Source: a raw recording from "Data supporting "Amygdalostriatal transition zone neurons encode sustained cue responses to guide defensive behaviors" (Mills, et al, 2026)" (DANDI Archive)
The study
The authors record from neurons of the amygdalostriatal transition zone (ASt), between the amygdala and the tail of the striatum, in freely moving mice during a reward-tone/shock-tone task or contextual fear conditioning. They ask how these neurons represent threat and reward cues and how this relates to defensive behaviour.

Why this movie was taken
It is one of many Miniscope sessions, collected to compare Drd1a- or Drd2-expressing cells across mice and contexts. Here male Drd1a-Cre mouse K029 is in the fear-conditioned context on day 4; another file shows the same mouse in the control context. Left: one-photon fluorescence of an unnamed calcium indicator (brighter when a neuron is active), mostly out-of-focus glow. Right: local change from each pixel's baseline (30th percentile of this clip), smoothed, with diffuse background subtracted; active cells are bright spots, paired light and dark edges residual motion. The 59.57 s clip (178 frames, about 0.34 s apart, each averaging 5 raw frames) starts 119 s into the recording. No stimuli are logged; behaviour is not shown. Motion-corrected by the authors; bleaching not corrected. Scale not recorded; the picture may be rotated or mirrored. The excerpt was not chosen for its content.

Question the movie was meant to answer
Does the activity of Drd1a-expressing ASt neurons change while the mouse is in the fear-conditioned context, and if so, where and when?

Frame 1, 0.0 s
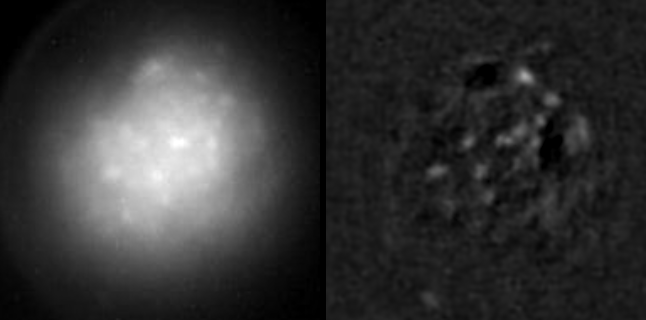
The filmed cells are Drd1a-expressing neurons of the amygdalostriatal transition zone, seen through a lens in a freely moving mouse. From work on neighbouring striatum, most are probably GABAergic spiny projection neurons: their resting potential is strongly negative, so they stay quiet until converging excitatory input, here likely from cortex, thalamus and amygdala, drives a burst. Dopamine at D1 receptors acts through cAMP to make such input more effective rather than firing the cells itself. Spikes open calcium channels, and the indicator reports the calcium rise, which outlasts the spikes. The experiment asks whether this population changes its activity while the mouse is in a context it learned to associate with shock.

At the start a sparse subset already seems active: roughly ten compact, cell-sized spots stand above their own baselines, the strongest near the edge of the labelled field and several weaker ones clustered centrally. The remaining cells merge into the diffuse glow of out-of-focus tissue, where a few bright somata may simply hold more indicator. The dark patches, one beside a broad pale band, probably reflect residual motion or background subtraction and cannot be read as inhibition. One frame cannot show whether the spots are rising or decaying, or tie them to threat.

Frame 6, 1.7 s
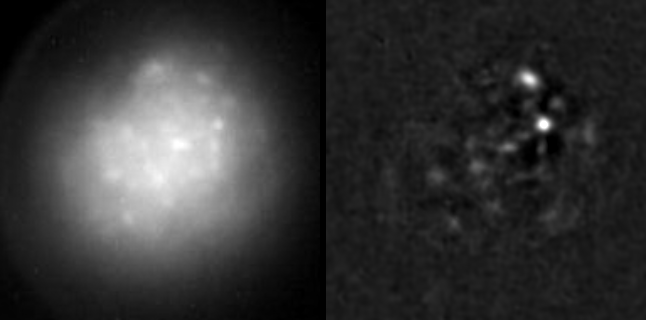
One Drd1a neuron has entered a strong burst of activity. Barely above its baseline at the start, it climbs frame by frame to become the brightest cell within about 1.3 s, and it now also stands out as a new compact spot in the raw fluorescence, so this is a true calcium rise rather than a shifted edge. Common indicators respond to a brief burst within a few tenths of a second, so a climb this long suggests repeated spiking, probably while converging excitatory input holds the cell depolarized.

The neuron near the edge of the field, already active, brightens more gradually. Most central cells do not join in, and several fade, so recruitment is cell-selective rather than a population-wide surge. Their fading could be calcium being cleared, but the dark patches shrink over the same interval, so tissue settling back into register may contribute. Without behaviour, neither rise can be tied to threat.

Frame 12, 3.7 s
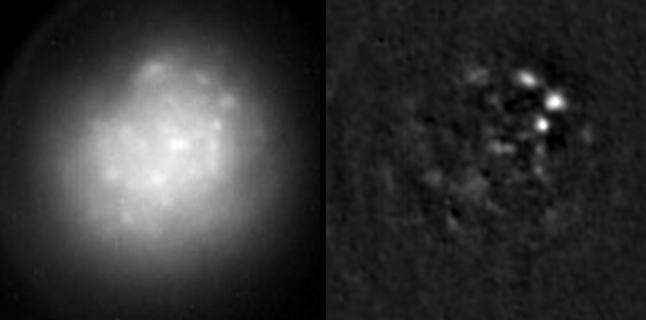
A third Drd1a neuron joins in, between the two already active and within a few cell widths of both. It begins faint, climbs from about 2.4 s onward and is the brightest of the three by 3.7 s, and it also emerges in the raw fluorescence, so this is a genuine calcium rise. Its climb of more than a second again suggests repeated spiking under sustained excitatory drive.

Meanwhile the neuron that burst earlier holds its peak and then fades modestly, and the edge neuron dims too. Their firing has probably slowed or stopped, with calcium now being pumped out, although both remain well above baseline. Activity is therefore staggered among neighbours. In other striatum, nearby projection neurons often share inputs and weakly inhibit each other through GABAergic collaterals; either could contribute, but three cells cannot show that one influences another. Most other cells show no comparable rise, so recruitment stays sparse.

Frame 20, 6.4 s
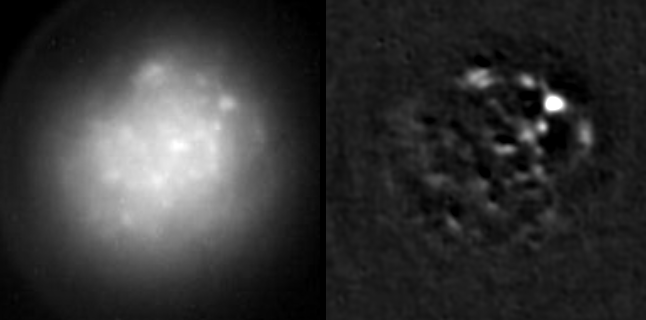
The third Drd1a neuron keeps gaining calcium while its two active neighbours lose it. Its signal grows from 3.7 s and its raw fluorescence stands out more clearly by 6.4 s, so its rise has now lasted about four seconds. That is far longer than a brief burst would need, so it probably keeps firing under prolonged excitatory drive, with calcium entry outpacing clearance. The earlier-bursting neuron and the edge neuron fade gradually without fresh peaks, as expected if their firing has slowed and calcium is being pumped out.

A fourth neuron is joining in, right beside the fading burst neuron. It climbs steadily from about 4 s and its soma brightens in the raw fluorescence too. The tissue drifts over the same interval by only about an eighth of a cell width, too little to produce such a rise. Its onset while its neighbour fades could reflect weak local inhibition lifting, but that is only a guess.

Two broader patches at the margins also brighten. They may be out-of-focus cells, but they are larger than a soma and shift with the tissue, so I would not count them yet, nor read the dark areas as inhibition.

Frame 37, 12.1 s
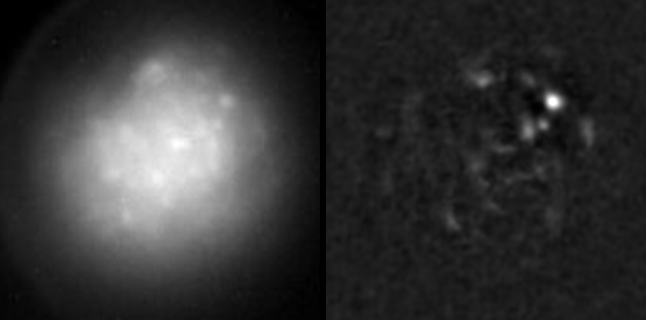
The third Drd1a neuron has passed its peak and is slowly losing calcium, though it is still the most active cell in view. Its signal declines from about 7 s and its raw fluorescence dims, with no fresh rise. A decline lasting roughly five seconds is longer than many indicators need to recover from a brief burst, so firing probably tapers rather than stopping abruptly. Slow calcium clearance or a slow indicator could also stretch it. The burst and edge neurons keep fading.

The fourth neuron, beside the burst neuron, instead climbs on until about 9.4 s and becomes the second most active cell, reaching roughly half the third neuron's signal. Its rise has lasted more than five seconds, which again suggests prolonged spiking; it then fades by 12.1 s. A deeper neuron, well away from this group, begins a weak rise near 11 s that peaks at about 11.8 s, probably a short burst.

The marginal patches and streaks weaken, return and weaken again together, following tissue movement rather than coordinated activity. The local episode is subsiding, with no evidence of population-wide recruitment.

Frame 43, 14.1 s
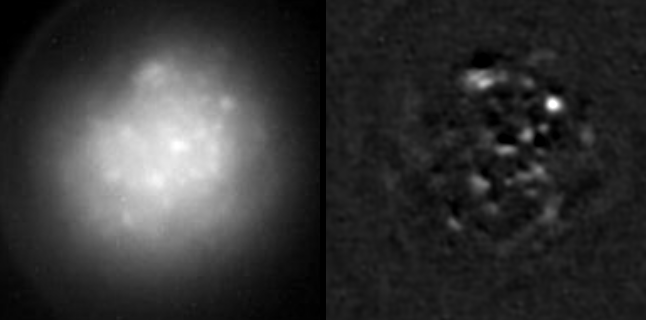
Another Drd1a neuron appears to give a short calcium transient, this one deeper in the labelled field and several cell widths from the earlier trio. It is barely above baseline at 12.5 s, rises by 13.1 s, stays near its peak at 13.5 s and is already dimmer by 14.1 s. A matching soma brightens in the raw fluorescence before tissue movement becomes strong, which favours real activity. Its rise of roughly half a second fits a brief burst, unlike the third neuron's seconds-long climb, so its excitatory drive was probably short-lived. The third neuron remains the most active cell and shows no clear new burst.

From about 13.5 s, paired light and dark edges spread across the field while the third neuron itself shifts slightly, so the tissue is moving as a whole, perhaps with the head. The brightening upper margin and many small central spots therefore cannot be counted as population recruitment, and the fading of the new cell may be partly exaggerated.

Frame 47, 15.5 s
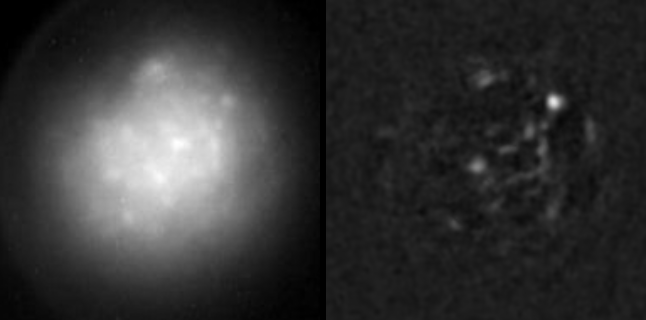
A Drd1a neuron in the deeper part of the field begins a new calcium rise as the tissue settles. It is absent through 14.8 s, appears at 15.1 s and is a compact, rounded spot by 15.5 s, while almost every movement-related edge weakens. That opposite trend favours firing, with a rise of a few tenths of a second suggesting a short burst. It lies about one cell width from the cell that fired near 13.5 s, so these are two neighbours firing in turn. Its position instead matches the weak rises seen near 2 and 12 s, so one neuron is probably being driven repeatedly. The neighbour's spot fades as it appears, as expected if that cell's calcium is being cleared.

The third neuron is still the most active cell but gives no new burst; its slight dimming fits continued calcium clearance. The upper-margin patch and many central spots hold steady, then collapse together between 15.1 and 15.5 s, supporting tissue displacement rather than population firing. The thin branching line left behind is more likely a vessel or tissue edge than active neurites. Recruitment remains sparse.

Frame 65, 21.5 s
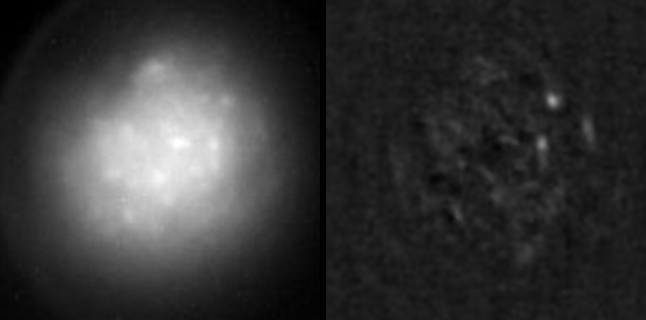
Another Drd1a neuron, a few cell widths from the third neuron, takes up activity as others decline. It is faint at 15.5 s, becomes a distinct rounded spot by 16.5 s, peaks around 17.5 to 18.5 s and then fades slowly. A soma also brightens at the matching place in the raw fluorescence, while its active neighbour barely moves, so this is probably real calcium entry. A rise of a second or two suggests repeated spikes, followed by slower firing and clearance. It lies on the branching line I attributed to a vessel or tissue edge, so part of that line was probably this cell.

The deeper neuron does not simply fade: after dimming to about 16.5 s it brightens again near 17 s, in calm tissue, before clearing by about 19 s. Two short transients less than two seconds apart suggest brief, repeated excitatory drive rather than one burst. The third neuron continues its long decline.

The upper-margin patch broadens, then nearly vanishes at 21.5 s as movement streaks return, so it probably depends partly on tissue position. Activity remains sparse and staggered.

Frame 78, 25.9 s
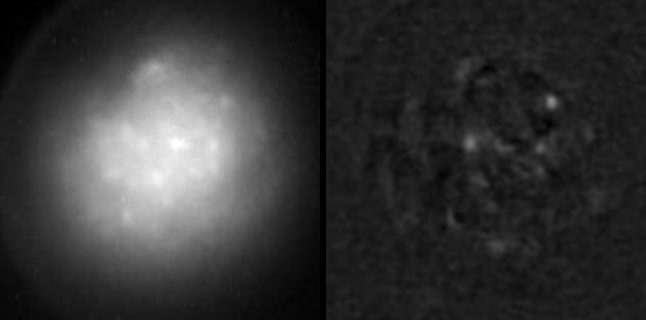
A Drd1a neuron in the central part of the field, several cell widths from the earlier active group, probably begins a new calcium rise. It is not distinct at 24.6 s, diffuse at 25.2 s and a compact, rounded spot by 25.9 s. A rise of about a second would fit a few spikes driven by fresh excitatory input. Its soma barely separates from the raw glow, and movement edges are returning, so I hold this as likely rather than certain.

The brightest long-active neuron keeps nearly the same signal through both still and moving periods. Its calcium is clearly not falling fast, so low-rate firing may be offsetting clearance. Its neighbour and the edge neuron fade, suggesting their firing has waned.

Many elongated spots sharpen around 22.2 to 22.9 s and collapse together by 23.6 s, as expected from tissue displacement rather than shared firing. The broad patch at the lower margin could also be displacement. Recruitment remains sparse.

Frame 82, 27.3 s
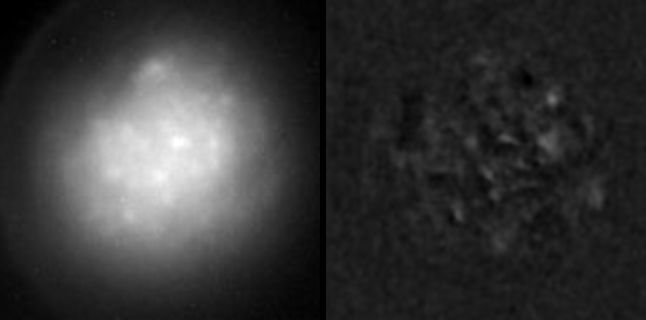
The central Drd1a neuron is already losing calcium, so its firing was probably brief. Its rounded spot is strongest at 25.9 s and weakens frame by frame, yet is still compact at 26.9 s when most movement edges have faded. That persistence strengthens the case for real activity, and a decline of just over a second fits a short burst followed by clearance.

Two broader patches gain signal meanwhile, one a few cell widths from the brightest long-active neuron and another nearer the field margin. Both grow between 26.3 and 26.6 s and persist through the quieter 26.9 s frame, so out-of-focus Drd1a cells or their dendrites may be active. Neither resolves into a soma in the raw glow, however, and a lasting shift in tissue position could also explain them.

The long-active neuron dims only slightly. The thin streaks returning across the centre at 27.3 s fit renewed tissue movement, so firm recruitment remains sparse.

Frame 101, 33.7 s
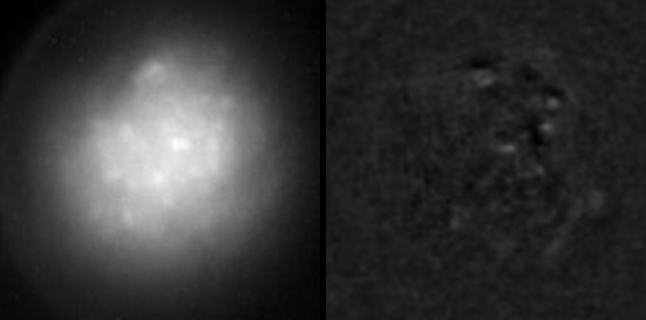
The long-active Drd1a neuron still holds its calcium above baseline, but the level is falling slowly. Its spot is compact and bright at 29.3 s and weaker in the calm 32.6 s frame, so its firing has probably thinned until clearance outpaces calcium entry.

The broad patch beside it behaves differently: it persists to 28.3 s, is much weaker at 29.3 s and has nearly gone by 32.6 s. Because much of this fading occurs while movement edges are few, out-of-focus activity subsiding remains plausible, though a focus change could look the same. From about 28 to 33 s no cell gains calcium strongly, so this is the quietest stretch so far.

At 33.7 s a small rounded spot, absent at 32.6 s, appears next to the long-active neuron. It lies within about half a cell width of the neuron that burst at 1.7 s, so that cell may be starting to fire weakly again. It adjoins a dark area and the upper-margin edges return with it, so displacement could contribute. The elongated central spot, seen also in the strong movement at 31.6 s, sits on a steadily bright soma and probably reflects shift. No population-wide recruitment is evident.

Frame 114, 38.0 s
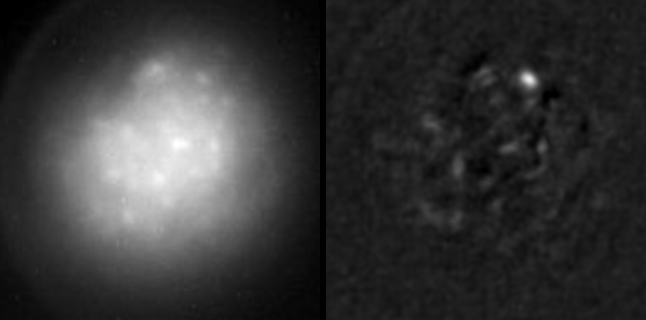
The Drd1a neuron at the field margin enters a strong new burst. A faint hint appears at its position at 35.7 s, it is distinct by 36.7 s and still brightening at 38.0 s, when it is clearly the most active cell. Its soma also emerges from the raw glow, so this is real calcium entry, and a rise of more than two seconds suggests repeated spiking under renewed excitatory drive. It is the edge neuron that was already active at the start and peaked near 2 s: its position matches to within a small fraction of a cell width, after a silence of more than ten seconds. The same neuron is thus driven twice in this context.

A deeper, elongated spot precedes it, rising from about 34.3 s, peaking near 35.7 s and then fading gradually, so that it is still visible at 38.0 s. Tissue displacement is too small to explain it, so a slightly defocused neuron probably fired and its firing is tapering, though no sharp soma confirms it. The two rounded spots seen in the earlier group at 33.7 s weaken, consistent with waning activity, although adjacent dark edges show that displacement contributes. Recruitment stays sparse; nothing here ties it to threat.

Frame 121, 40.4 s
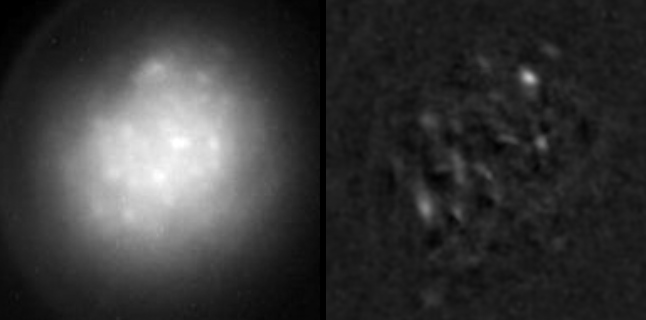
The Drd1a neuron at the field margin has passed its peak and is beginning to lose calcium. Its spot stays near maximum until about 38.7 s, then dims gradually, and its soma also fades in the raw glow. A slow decline over nearly two seconds, with no fresh peak, suggests that its excitatory drive is waning and firing is tapering while calcium is cleared. It is still the most active cell.

A second neuron, on the far side of the field, is probably recruited meanwhile. It is faint at 38.0 s and gains signal through to 40.4 s, brightening in the raw fluorescence as well, and the tissue moves too little to account for it. Its elongated, soft outline suggests a cell out of focus, and a climb of more than two seconds suggests repeated spiking.

A small rounded spot below the margin neuron also grows and persists as nearby streaks weaken. It lies close to the cell that was active near 18 s, but it overlies a steadily bright soma and its position drifts, so new firing there is uncertain. Activity is limited to a few cells.

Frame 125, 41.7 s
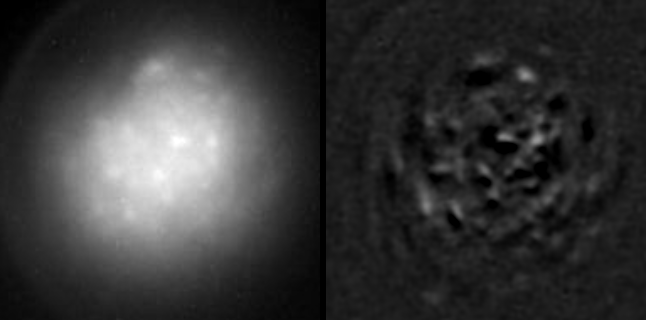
The Drd1a neuron at the field margin keeps losing calcium, with no fresh burst. Its spot dims a little in each frame from 40.4 to 41.7 s and its soma sinks further into the raw glow, which fits tapering firing and continued clearance. The elongated source on the far side has reached its peak, near 40.7 s, and only begins to decline, so its firing has probably slowed later than the margin neuron's.

The brain tissue itself shifts from about 41.1 s. Dark areas deepen together beside many cells, and bright somata gain a bright side and a dark side, which means displacement, not coordinated inhibition or excitation. The raw somata also soften, so a focus change may exaggerate the margin neuron's decline. The rounded spot below the margin neuron strengthens in step with these edges and slides along its steadily bright soma, which weakens the case for new firing there. The build-up over about a second could accompany a head or posture change, but behaviour is not shown. No new recruitment is secure.

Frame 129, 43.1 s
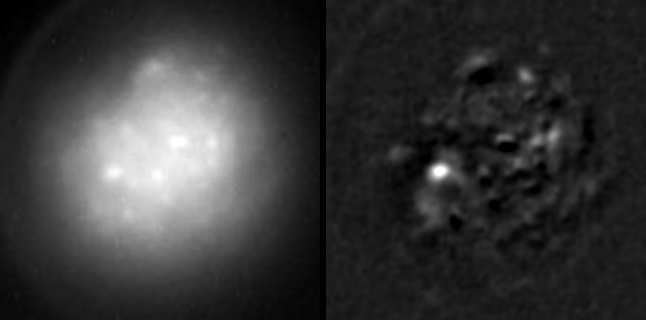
Another Drd1a neuron fires strongly, on the side of the field away from the margin neuron. Its soma was already faintly visible at 41.7 s, with only a weak streak above baseline. It then brightens in every frame and is still rising at 43.1 s, when it is by far the most active cell. The soma also stands out sharply from the raw glow, and it keeps growing as movement edges pass their peak at 42.4 s and weaken, so this is calcium entry rather than displacement. A continuous climb of about 1.3 s suggests repeated spikes under sustained excitatory input. It occupies the place of one of the spots present at 0.0 s, so it may have been active before.

A second neuron, below the margin neuron, begins to rise at almost the same time and is clearly above baseline by 43.1 s. It lies more than a cell width from the shifting rounded spot, and its growth exceeds what the tissue shift would produce, so it is probably a separate cell.

A faint haze spreads beside the strong burster, and the elongated source nearby broadens into a diffuse patch. Its dendrites or defocused neighbours may be active, but scattered light and tissue settling could look the same.

The margin neuron stays weakly above baseline without a new burst. Two separated cells are thus recruited soon after the tissue shift, so a link to movement is possible but untested.

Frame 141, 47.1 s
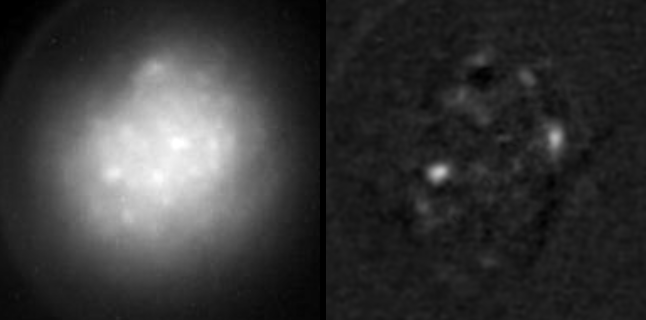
The strongly bursting Drd1a neuron has passed its peak and is losing calcium, so its excitatory drive has probably waned. Its spot is near maximum at 43.1 to 43.8 s, then shrinks and dims steadily to 47.1 s with no fresh rise, and its soma sinks back toward the raw glow. The haze and diffuse patch beside it mostly fade too, which fits scattered light, its dendrites or defocused neighbours quieting.

The second neuron, below the margin neuron, keeps gaining signal until about 45.1 s and remains clearly above baseline at 47.1 s, although nearly all movement edges collapse between 46.4 and 47.1 s. Its survival in calm tissue shows a real calcium rise, and a climb of three to four seconds favours sustained firing, with displacement adding little. It is not the rounded spot seen before 42 s, which lay about a cell width away and is weak once the tissue settles. Its elongated outline and blurred raw soma suggest a cell slightly out of focus.

The margin neuron fades further. Two separated cells thus overlap in activity, one peaking about a second and a half after the other, without population-wide recruitment or evidence that one drives the other.

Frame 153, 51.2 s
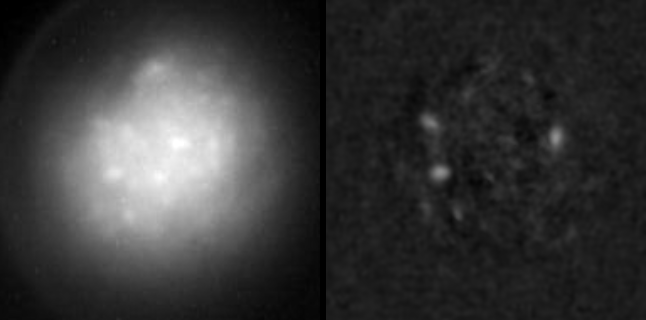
One Drd1a neuron fires again and another joins, while the earlier pair keeps losing calcium. The first is the deeper neuron that fired at 15.5 and 17 s, in exactly the same place: barely visible at 47.1 s, a compact spot by 47.5 to 47.8 s and clearly fading by 48.5 s. It appears while the tissue is calm and its raw fluorescence rises too, so this is a brief burst in a cell that is recruited repeatedly.

Its rapid fall, to half in little more than a second, is informative: if the cells handle calcium similarly, the indicator alone is not slow enough to explain the burst neuron's decline since 43.8 s, which took about five seconds to halve. That favours tapering firing there, though larger calcium loads can also clear more slowly.

Tissue movement rises briefly near 49.1 s. The second neuron, at the field margin on the burst neuron's side, starts to rise just then, peaks near 50 s and persists to 51.2 s as the edges weaken. Its signal exceeds what the small displacement could produce, so firing over a second or so is likely, although no distinct soma emerges from the raw glow. Recruitment remains sparse and staggered.

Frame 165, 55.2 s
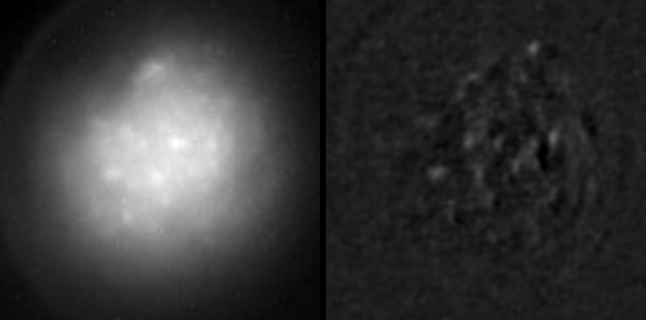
The recently active Drd1a neurons are falling quiet, with no strong replacement. The neuron at the field margin that appeared near 49.8 s loses signal in almost every frame and is barely detectable by 54.5 s, when most movement edges are weak. Its steady fall through both moving and calmer tissue is what a real transient would do: firing probably stopped or thinned and calcium was cleared. The strongly bursting neuron dims more slowly, still compact at 55.2 s, so residual spiking may be prolonging its tail. The elongated neuron across the field also weakens, though the dark edge now beside it means displacement contributes.

Two weaker cells fire meanwhile. A central neuron inward from the burst neuron rises between 53.2 and 54.2 s, with its raw fluorescence, then dims; it is the cell that fired at 25.9 s, so it too is used more than once. A small spot at the upper margin is absent at 54.2 s, brightens sharply by 54.9 to 55.2 s in the raw fluorescence as well, and sits where tissue movement would change little, so it is probably a very brief burst.

The paired central edges and upper-margin patch at 52.5 to 53.2 s indicate tissue movement and do not count as recruitment.

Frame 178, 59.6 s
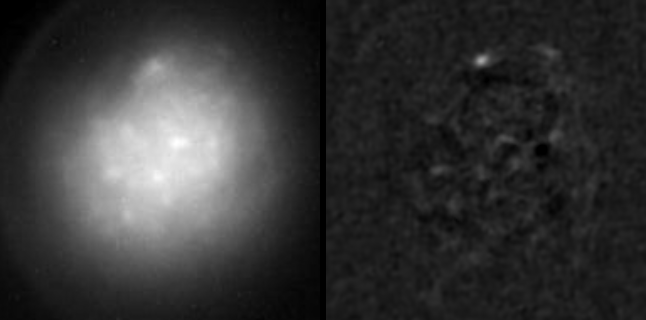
The deeper Drd1a neuron, inward from the strongly bursting one, fires another brief burst. It is weak at 55.2 s, a distinct spot at 55.9 to 56.5 s, diffuse by 57.2 s and gone by 58.2 s, as expected if a few spikes let calcium in and it was then cleared. It lies exactly where the transients of 15.5 and 47.8 s occurred, with much the same size and speed, so one neuron is repeatedly giving short bursts. The strongly bursting neuron continues its slow decline.

A cell at the upper margin probably becomes active too: it brightens from about 55.5 s, peaks near 57 s and then settles to a level that is still the strongest signal at 59.6 s. A dark band lies just beneath it and the bright raw structure there shifts slightly, but displacements as large earlier in the clip gave a much weaker spot here, so movement explains only part of the rise.

Over this minute, then, activity passes among a limited set of Drd1a neurons, several of them firing more than once, without any clear population-wide surge. Linking that to threat needs behaviour and the control context.

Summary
Drd1a neurons of the amygdalostriatal transition zone are probably mostly spiny projection neurons, held quiet by a strongly negative resting potential until converging excitatory input depolarizes them; dopamine at D1 receptors favours that response [PMC9892636]. Spiking admits calcium, which the indicator reports. Over this minute, activity passes among a limited set of cells in two main episodes. In the first, one neuron bursts by 1.7 s, when an edge neuron is already active. A neighbour climbs from about 2.4 s, peaks near 6.5 s and stays above baseline for some 30 s, and a fourth cell beside the burst neuron climbs from 4 to 9.4 s. Briefer transients follow near 13.5, 15.5 and 17 s, and a longer one near 18 s. After a small event at 25.9 s the field is nearly quiet from about 28 to 33 s. In the second episode a deep cell rises at 34 to 36 s, the edge neuron fires again, peaking near 38.4 s, and a far-side cell peaks near 40.7 s. Two separated cells then fire almost together, one strongest around 43.1 to 43.8 s, the other near 45 s. Short events follow near 47.8, 50, 54, 55 and 56 s, and a cell at the upper margin is probably active at the end. Tissue movement recurs, so many paired light and dark spots are not firing.

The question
Partly. Activity of individual Drd1a neurons clearly changes while the mouse is in the conditioned context. The firmest examples are the neighbour of the early pair (from 2.4 s), the edge neuron (near 2 and 38 s), and the two cells of 42 to 47 s, because their somata also brighten in the raw fluorescence and displacement cannot account for them. Changes are sparse and staggered, with no population-wide surge. The movie cannot show that context or threat causes them: there is no behaviour and no logged stimulus. A minute from the same mouse in the control context shows nearly the same field, with several of the same places active and a similar share of the field active over time (0.7% against 0.6% here). One clip each, from different points in the sessions, neither shows nor excludes a context effect. The clip's own baseline also hides steady firing, and dark areas cannot be read as inhibition.

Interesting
Calcium lasts very differently among cells: one neuron stays elevated for about 30 s, while the deeper neuron's bursts halve in little more than a second. Prolonged low-rate firing, or slower calcium handling, could explain this. I am confident of the difference, not the cause; recording spikes alongside calcium would separate them.

The same cells fire repeatedly. The edge neuron fires near 2 and 38 s, the deeper neuron at about 2, 12, 15.5, 17, 48 and 56 s, and the central neuron at 25.9 and 54 s, each within a small fraction of a cell width. The strong burster of 43.1 s also occupies a place already bright at 0.0 s. This suggests a reused active subset, perhaps sharing inputs or higher excitability. Confidence is fairly high for identity, low for the cause. Tracking cells across full sessions and both contexts, against shuffled event times, would test it.

Firing and tissue movement may be linked. The longest displacements, about 5 to 11 s and 41 to 46.5 s, fall in the two episodes of greatest activity, which could reflect movement or posture. But the first bursts precede displacement, and others, such as those of 35 and 47.8 s, begin in calm tissue, so confidence is low. Aligning many bursts to head acceleration and scored freezing, with an activity-independent fluorophore as motion control, would test it.

